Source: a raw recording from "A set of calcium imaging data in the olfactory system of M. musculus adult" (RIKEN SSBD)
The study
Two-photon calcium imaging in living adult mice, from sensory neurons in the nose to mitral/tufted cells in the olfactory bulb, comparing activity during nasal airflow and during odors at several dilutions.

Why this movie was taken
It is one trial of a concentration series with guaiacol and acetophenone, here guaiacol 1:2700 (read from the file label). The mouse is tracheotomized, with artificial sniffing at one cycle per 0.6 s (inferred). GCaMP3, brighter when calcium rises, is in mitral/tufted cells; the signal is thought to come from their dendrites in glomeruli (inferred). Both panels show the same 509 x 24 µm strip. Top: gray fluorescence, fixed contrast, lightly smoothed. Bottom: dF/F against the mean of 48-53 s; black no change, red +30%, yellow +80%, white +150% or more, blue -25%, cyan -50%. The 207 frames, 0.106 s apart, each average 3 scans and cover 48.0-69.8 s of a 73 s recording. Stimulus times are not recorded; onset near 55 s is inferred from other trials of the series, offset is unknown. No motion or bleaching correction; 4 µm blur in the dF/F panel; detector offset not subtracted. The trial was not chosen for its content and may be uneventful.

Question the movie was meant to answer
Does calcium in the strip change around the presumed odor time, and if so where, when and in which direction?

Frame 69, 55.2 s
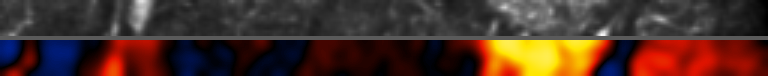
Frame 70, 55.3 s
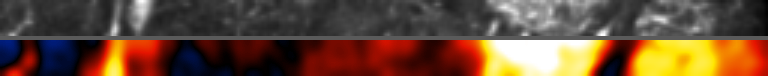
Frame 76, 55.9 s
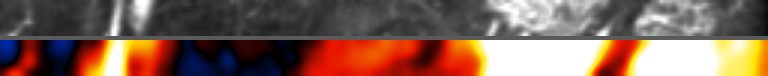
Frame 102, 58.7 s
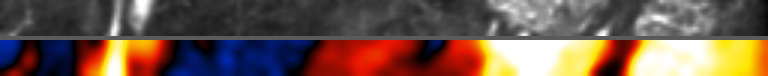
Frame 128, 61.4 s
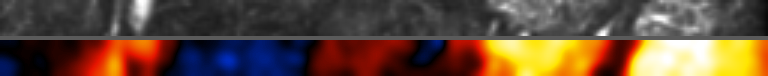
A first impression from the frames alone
Two suppressed territories start and stop at different times, as if different active glomeruli inhibit them. Seen: parts of the far-left tissue stay below baseline from the first odor upswing (55.2 s), while the neuropil beyond the thick profile still holds small positive patches at 55.3-55.9 s and becomes broadly low only by about 56.7-57.9 s. At the end the order is similar: the far-left low is already fading at 61.0-61.4 s, when the left glomerular territory and the thin process are falling steeply. The neuropil beyond the thick profile stays about 10% low until 61.7 s, while the second territory is still strong. Known: periglomerular, short-axon and granule cells can inhibit selected glomeruli. Inference: far-left inhibition may follow the first excited glomerulus, and inhibition beyond the thick profile may need slower or longer-lasting drive. The notes treat inhibition as one event with one ending.

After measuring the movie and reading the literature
One quieted patch recovers a sniff before another
In four of five odor trials on one strip of one mouse's olfactory bulb, a patch that lost its normal sniff-by-sniff calcium pulses during odor began to recover one sniff (0.6 s) before a second such patch, and the visible strongly active glomeruli do not explain the delay.

Three limits come first. The recovery order holds in four of five trials, all from one strip in one mouse. Odor valve times and sensory-axon images do not exist here, so the cause is untested. In the guaiacol trials a small excited component in the second region, 2-5% of the first strong glomerulus, could hide its earliest rise.

The far-left tissue and the neuropil beyond the thick profile are not silent before odor. Both pulse with each artificial sniff at about 1.67 Hz, roughly ±7-10%. The blue areas are chiefly places where those pulses vanish during odor. Single stills catch different phases, so timing must be compared at like phases.

Done that way, the first reader's onset claim shrinks. In guaiacol 1:2700 the far-left peak is gone in the first odor sniff; the other region is partly reduced then and fully in the next. In the three acetophenone trials both fall in the same sniff.

The offset claim is stronger. In the main movie the far-left pulse returns at 61.34 s and the other at 61.94 s, in every sub-region and peak window tried. Guaiacol 1:100 agrees but for one sub-region with two windows; acetophenone 1:2700 and 1:8100 agree, though there the second region had partly recovered and then dipped. Acetophenone 1:900 shows no order; its second region had recovered during odor. By troughs the lag is less exact. Three-scan averaging (0.106 s) and display blur are too fine to make a 0.6 s lag; the dF/F baseline cannot either, since the gray panel was used.

The proposed cause does not survive the other trials. In guaiacol 1:100 the second glomerulus pulses to the end, yet the neuropil recovers. In two acetophenone trials both strong glomeruli have stopped and the neuropil still waits. Acetophenone drives the thin process and first glomerulus less but lowers the far left more. Glomeruli outside the strip remain possible.

What remains is two territories whose recovery differs. Reduced sensory drive is at least as good as lateral inhibition: suppressive M/T calcium was nearly always accompanied by lower glutamate (PMC8059884), the nearest paper opened. Sparse lateral inhibition (PMC6367436) and inhibited or OFF regions (PMC3578271) are also known. Only the repeatable order is left as possibly new, and the likely source paper, Iwata and colleagues 2017, which could not be read, may plot it. Imaging sensory axons of the same strip with recorded valve times would separate peripheral from circuit causes.

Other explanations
1. Reader's pairing (first glomerulus/thin process holds FL, second glomerulus holds BT). For: in the main movie G2 still swings 0.56 in sniff 1 while BT is low; FL recovery coincides with G1's loss of upswing in 4 of 5. Against: in Gua100 G2 keeps swinging (0.63-0.74) and is at +2.0 at 65 s, yet BT recovers at 61.78 s; in Ace2700 and Ace8100 both G1 and G2 have stopped while BT waits; acetophenone drives thin (0.5 against 2.7-2.9) and G1 (1.4-1.6 against 2.6-2.8) less but FL is lower (-0.11 against -0.06 to -0.08). About 0.1. Glomeruli outside the strip untested.

2. Reduced sensory drive with receptor-specific recovery. For: PMC8059884, suppressed M/T calcium nearly always accompanied by suppressed glutamate; odor dependence. Against: in that study M/T suppression was significantly more frequent than glutamate suppression under anesthesia (1.8% against 0.7% of pairs); no input imaging here. About 0.4.

3. Circuit inhibition from unseen or diffuse sources, slower to release in BT. For: BT troughs sink in guaiacol; rebound in both. Against: rebound also fits receptor recovery; trough deepening is absent in Ace900 (+0.5 SD). About 0.35.

4. A mixed signal: a small G1-timed excited component in BT hides its first rise. For: 2-5% of G1 suffices in guaiacol. Against: 20% does not alter Ace2700 or Ace8100; BT ends 129 µm from G1, and point-scanned two-photon light is not shared between distant pixels (established knowledge), so it would have to be real dendrites. About 0.15.

5. FL rise is an independent OFF excitation. For: large overshoot in guaiacol; thin process has an offset burst in Ace900 (0.38). Against: first FL peak is 0.64-1.64 of the return to baseline and sniff-phased. About 0.1.

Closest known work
Nearest: PMC8059884 (passages opened): calcium in M/T dendrites with glutamate in the same glomeruli. Same: suppressive M/T responses and diverse timing over sniffs. Differs: attributes suppression mainly to reduced excitatory drive; the passages read do not compare the recovery sniff of suppressed regions. Left as new: only the repeatable order of recovery between two territories at odor end.

PMC6597857 (passages opened): artificial inhalation with M/T imaging; inhalation-linked suppression is sparse and its detection depends on baseline activity. Single inhalations; no offset order in passages read.

PMC3578271 (passages opened): INHIBITED and OFF glomerular regions (11% and 2% of responding regions). No paired territories in passages read.

PMC6367436 (passages opened): strong lateral inhibition comes from about 5% of surrounding, unorganized glomeruli. No odor-offset timing in passages read.

PMC13116878 (passages opened): summarizes airflow responses in about half of OSN glomeruli and 80% of mitral-linked glomeruli. Fits the baseline pulses.

PMC7335155 (passages opened): OSN inhibitory responses and antagonism. Fits the peripheral rival.

PMC3610170 (passages opened): M/T glomerular dynamics and sniffing; no such comparison in passages read.

PMC4801895 (listing only; not opened): optical map of inhibition in space and time.

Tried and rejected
Broad-left ROI including the bright branched process (0-48 µm): excitation mixes with suppression. Onset stagger of 1-2 s: rejected after phase matching. Phase shift as main cause of the BT low: amplitude loss dominates, but phases do move in places (BT 72-86 bins 75 to 58° in Ace900 and 24 to 2° in Ace2700; BT 58-72 bins -9 to +24° in Gua100), so a small shift is not excluded. Fraction-of-recovery for BT in acetophenone: discarded, denominator near zero. My earlier figure that bleed-through must reach about 20% of G1 applies to hiding full BT recovery; first detectable rise is altered by 2-5% in guaiacol, so that exclusion was too strong. Trough scoring: lag becomes 1-3 sniffs. Lateral motion: none found; axial focus not testable. Drive of BT by G2: contradicted. No valve trace, so odor end is inferred from G1.

